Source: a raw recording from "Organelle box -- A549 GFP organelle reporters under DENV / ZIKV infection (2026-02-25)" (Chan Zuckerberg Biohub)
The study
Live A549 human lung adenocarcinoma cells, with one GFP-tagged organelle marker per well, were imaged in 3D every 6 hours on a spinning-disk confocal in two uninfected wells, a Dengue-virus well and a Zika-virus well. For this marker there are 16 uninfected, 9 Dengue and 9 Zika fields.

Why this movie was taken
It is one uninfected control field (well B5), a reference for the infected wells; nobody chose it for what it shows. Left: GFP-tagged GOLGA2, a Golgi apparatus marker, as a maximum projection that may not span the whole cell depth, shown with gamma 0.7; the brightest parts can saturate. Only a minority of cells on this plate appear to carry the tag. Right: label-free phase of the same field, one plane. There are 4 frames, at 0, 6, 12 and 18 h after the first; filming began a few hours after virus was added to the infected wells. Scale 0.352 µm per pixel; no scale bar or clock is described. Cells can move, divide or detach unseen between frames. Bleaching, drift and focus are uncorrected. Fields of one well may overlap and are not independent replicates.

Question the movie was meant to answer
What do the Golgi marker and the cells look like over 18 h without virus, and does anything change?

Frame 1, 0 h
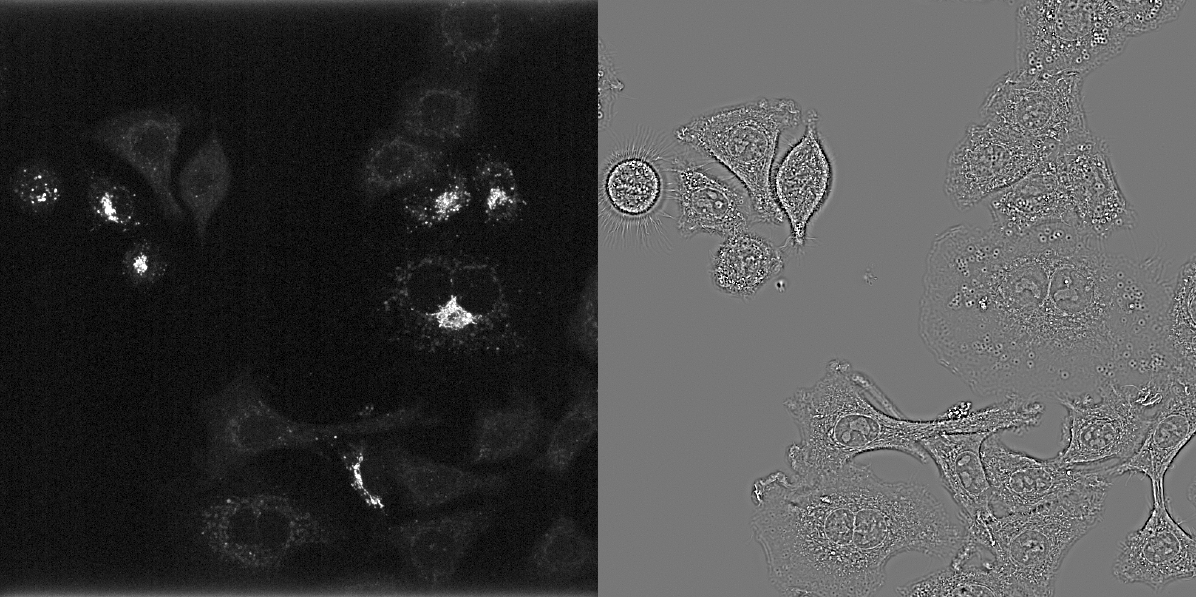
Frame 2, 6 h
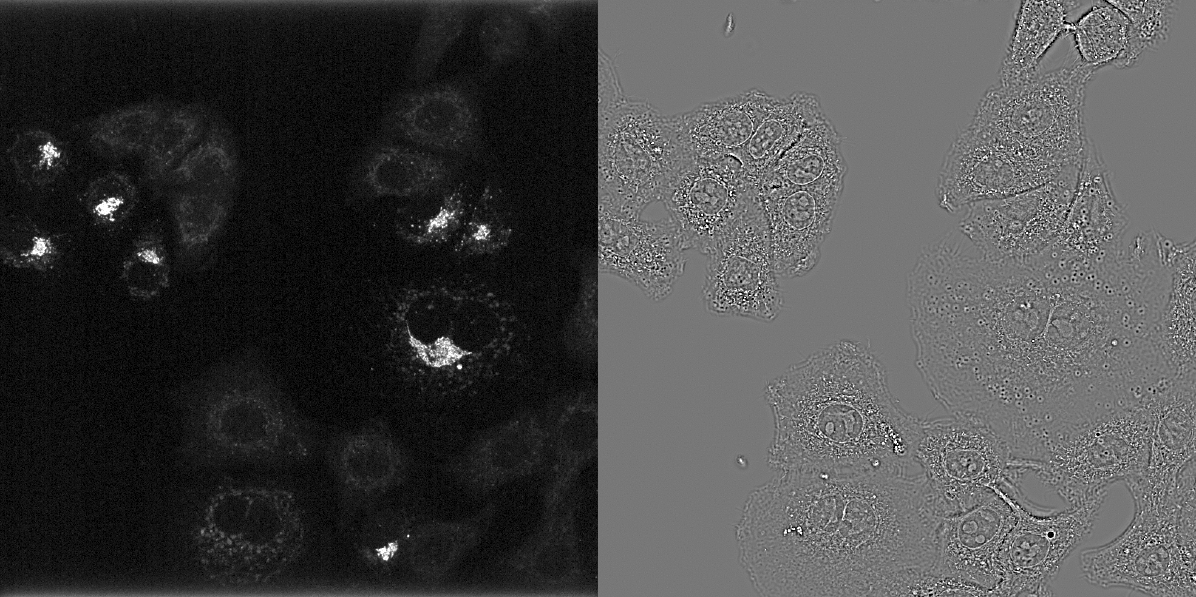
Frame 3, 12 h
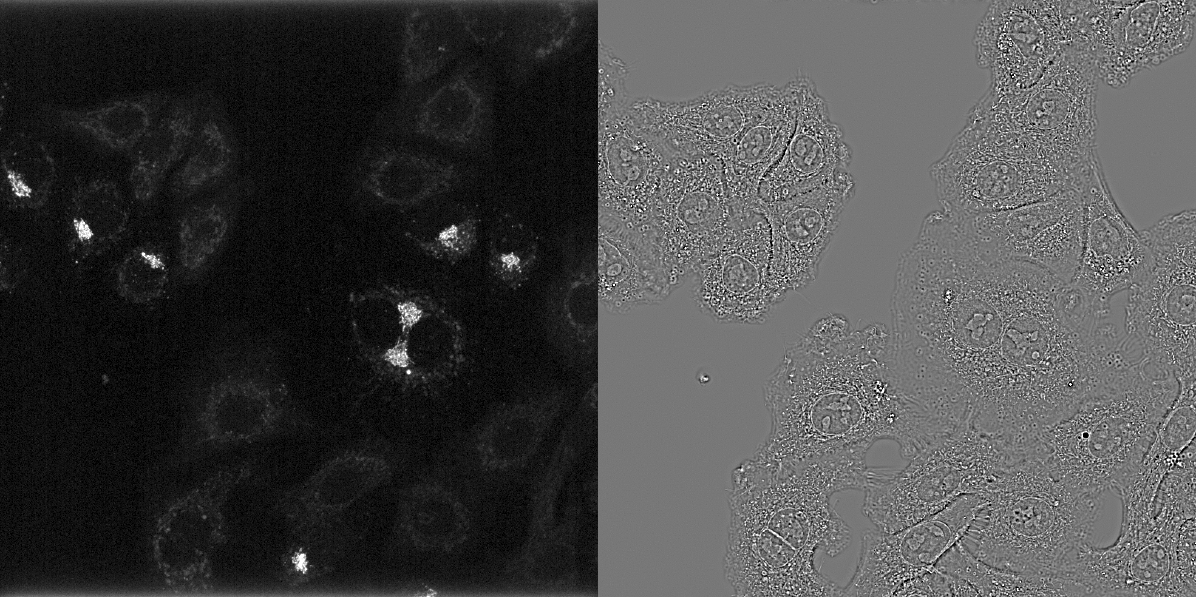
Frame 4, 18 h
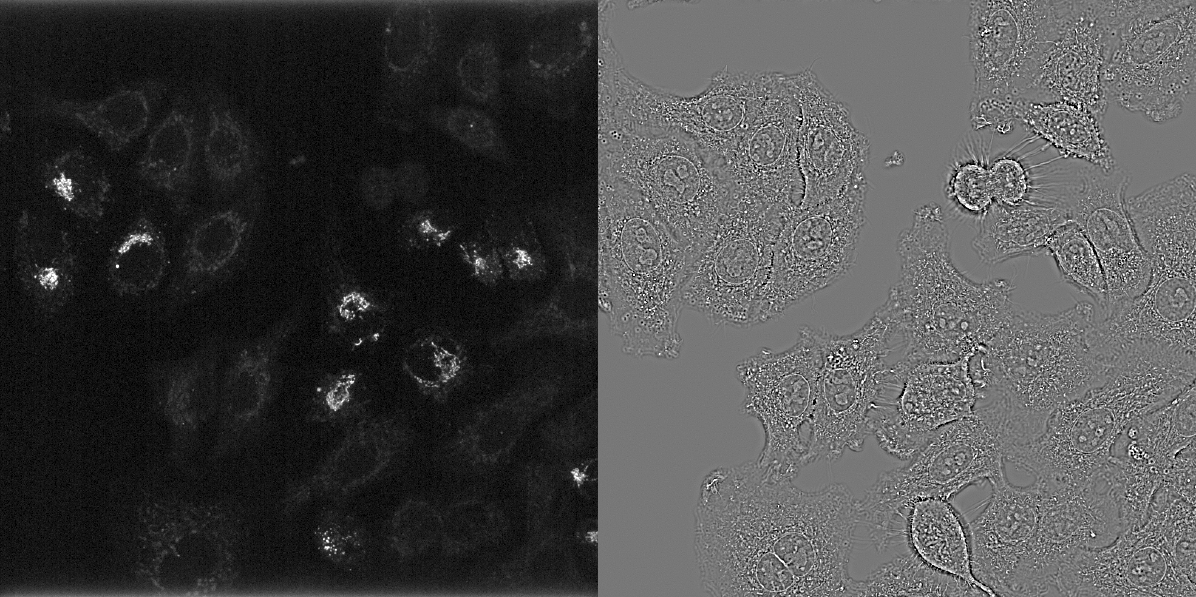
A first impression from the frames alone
Binucleate cell with a two-lobed Golgi is replaced by three cells, a possible tripolar division. Seen: one spread cell with two nuclei and two linked GOLGA2 lobes at 12 h; three separate cells with their own GOLGA2 masses there at 18 h, together carrying about the parent's signal by the earlier notes. Known: binucleate cells often carry extra centrosomes, which can build multipolar spindles. Inference: each of the three daughters could reassemble a Golgi, so organelle inheritance can survive a tripolar split, at least initially. The spindle and the cleavage both fell in the 6 h gap.

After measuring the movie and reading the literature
A two-nucleus cell probably divided into three
Between two pictures taken six hours apart, one large cell with two nuclei disappears and three cells lie in its place, each with its own Golgi; a three-way division, already known for such cells, is the likeliest cause, but the division itself was not filmed.

The division was not seen, and the tests that would prove it (spindle, cleavage, nuclear volume, centrosomes) cannot be run on four frames six hours apart. What is seen, in one cell, holds up. At 12 h a very spread tagged A549 cell has two nuclei and two Golgi lobes joined by a strand. At 18 h it is gone, and three smaller tagged cells lie in its territory, each with its own Golgi, around one granular junction. The maximum projection can distort Golgi totals, but the separate phase plane also shows the replacement.

The best reason to link all three to the parent is the accounting of neighbours. Two tagged cells above become three, the left one plausibly splitting into halves (246 to 129 + 124). The bottom tagged cell has a rounded, tailed, dimmer successor. Scoring every assignment by signal and displacement, with an edge arrival allowed, ranks one-to-three first in 16 of 16 settings, but often narrowly, with assumed errors and no penalty for the rarity of tripolar division.

Several measurements do not help or point the other way. The three carry 1.14-1.29 of the parent's signal and any two carry 0.73-0.90. Other cells drift by 0.85-1.5, and two divisions read by eye gave 1.03 and 1.28, so totals cannot count daughters. The looser Golgi is not unique to the three. A second nucleus in the right or lower cell is not excluded, so four poles with incomplete cleavage would look the same. An arriving cell would need about 55-61 µm in 6 h. The median matched displacement is 11.7 µm, but 12 of 192 crude matches reached 50 µm, some surely mismatches. I therefore put multipolar division at about 0.7 and bipolar division plus an arrival at about 0.2.

It did not repeat in five other movies. Of four binucleates noticed, one became three, two stayed undivided and one apparently died in a Zika-well field. No rate or general claim follows.

The record does not mention it. The nearest opened paper, PMC5355243, films a binucleate bronchial cell dividing into three; PMC13325660 reports spontaneous tripolar division at about 1-2% in MCF10A. The event is a new example of a known kind. What is left as new is only the Golgi readout, about 37, 30 and 33% in three putative daughters. The archive's 3D stacks and nuclear predictions could test the nuclear count; filming every 5-10 minutes with DNA and centrosome labels would settle the division.

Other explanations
1. Bipolar division plus one arriving tagged cell, about 0.2. For: two of three carry 0.73-0.90 of the parent signal, within or near the spread of other cells; tagged cells appear at the right edge by 18 h; long matched jumps occur (12 of 192, upper bound). Against: the bottom cell would need about 61 µm in 6 h and a replacement at its old site; an edge arrival needs about 55 µm to reach the right-hand cell; median matched displacement is 11.7 µm and the 90th percentile 37.8 µm.

2. Three bipolar divisions with cells swapped (3 to 6 tagged cells), about 0.05. For: regional total roughly conserved (1089 to 1178, my sums). Against: scores 7.26-8.22 against 2.51, and some versions need a signal ratio of 1.68.

3. Four-pole division with incomplete cleavage: included in the multipolar reading, not separable.

4. Cleavage without mitosis, or fragmentation, about 0.03. Against: the three look like whole adherent cells; nuclei seen clearly only in some.

5. Imaging artefact, about 0.02. The projection or its limited depth could merge, hide or dim Golgi masses and so alter the totals and shares. It could not easily make three bodies, because the separate phase plane also shows the binucleate gone and cells in its place, and neighbours are traceable. The 6 h gap is what leaves the lineage open.

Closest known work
Nearest: PMC5355243 (opened, passages). Live imaging of human bronchial epithelial cells; a binucleate cell undergoes tripolar mitosis into three daughters. Same event; differs in cell type, asbestos study, chromosome FISH readout, and no Golgi readout in the passages read.

PMC13325660 (opened, passages): spontaneous multipolar, mostly tripolar, mitosis in untreated MCF10A, about 1-2%; 99.4% survival of tripolar-born cells. No organelle readout in the passages read.

PMC10941482 (opened, passages): an intact Golgi ribbon at mitotic entry gives multipolar spindles and binucleation; not Golgi inheritance by three daughters in the passages read.

PMC9263219 (opened, passages): review of spindle-mediated Golgi partition into two ribbons.

PMC6199859 (opened, passages): A549 polyploid giant cells after staurosporine; no tripolar passage among those shown.

PMC11287020 (opened, no match for A549 or tripolar).

PMC6721694, PMC3208627, PMC2289843, PMC4891019 (not opened, abstract openings only): multipolar division of polyploid, tetraploid or cancer cells.

Left as new: only the Golgi readout in three putative daughters, in one cell.

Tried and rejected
GFP total as a daughter counter: rejected. Nuclear area or volume: abandoned, outlines masked and one phase plane. Low Golgi saturation as a lineage mark: weak, shared by other cells. Displacement matching as a speed limit: only a loose upper bound, since blob counts change between frames and include dim or debris signal. First assignment score lacked edge arrivals and used one setting; repeated with both varied.

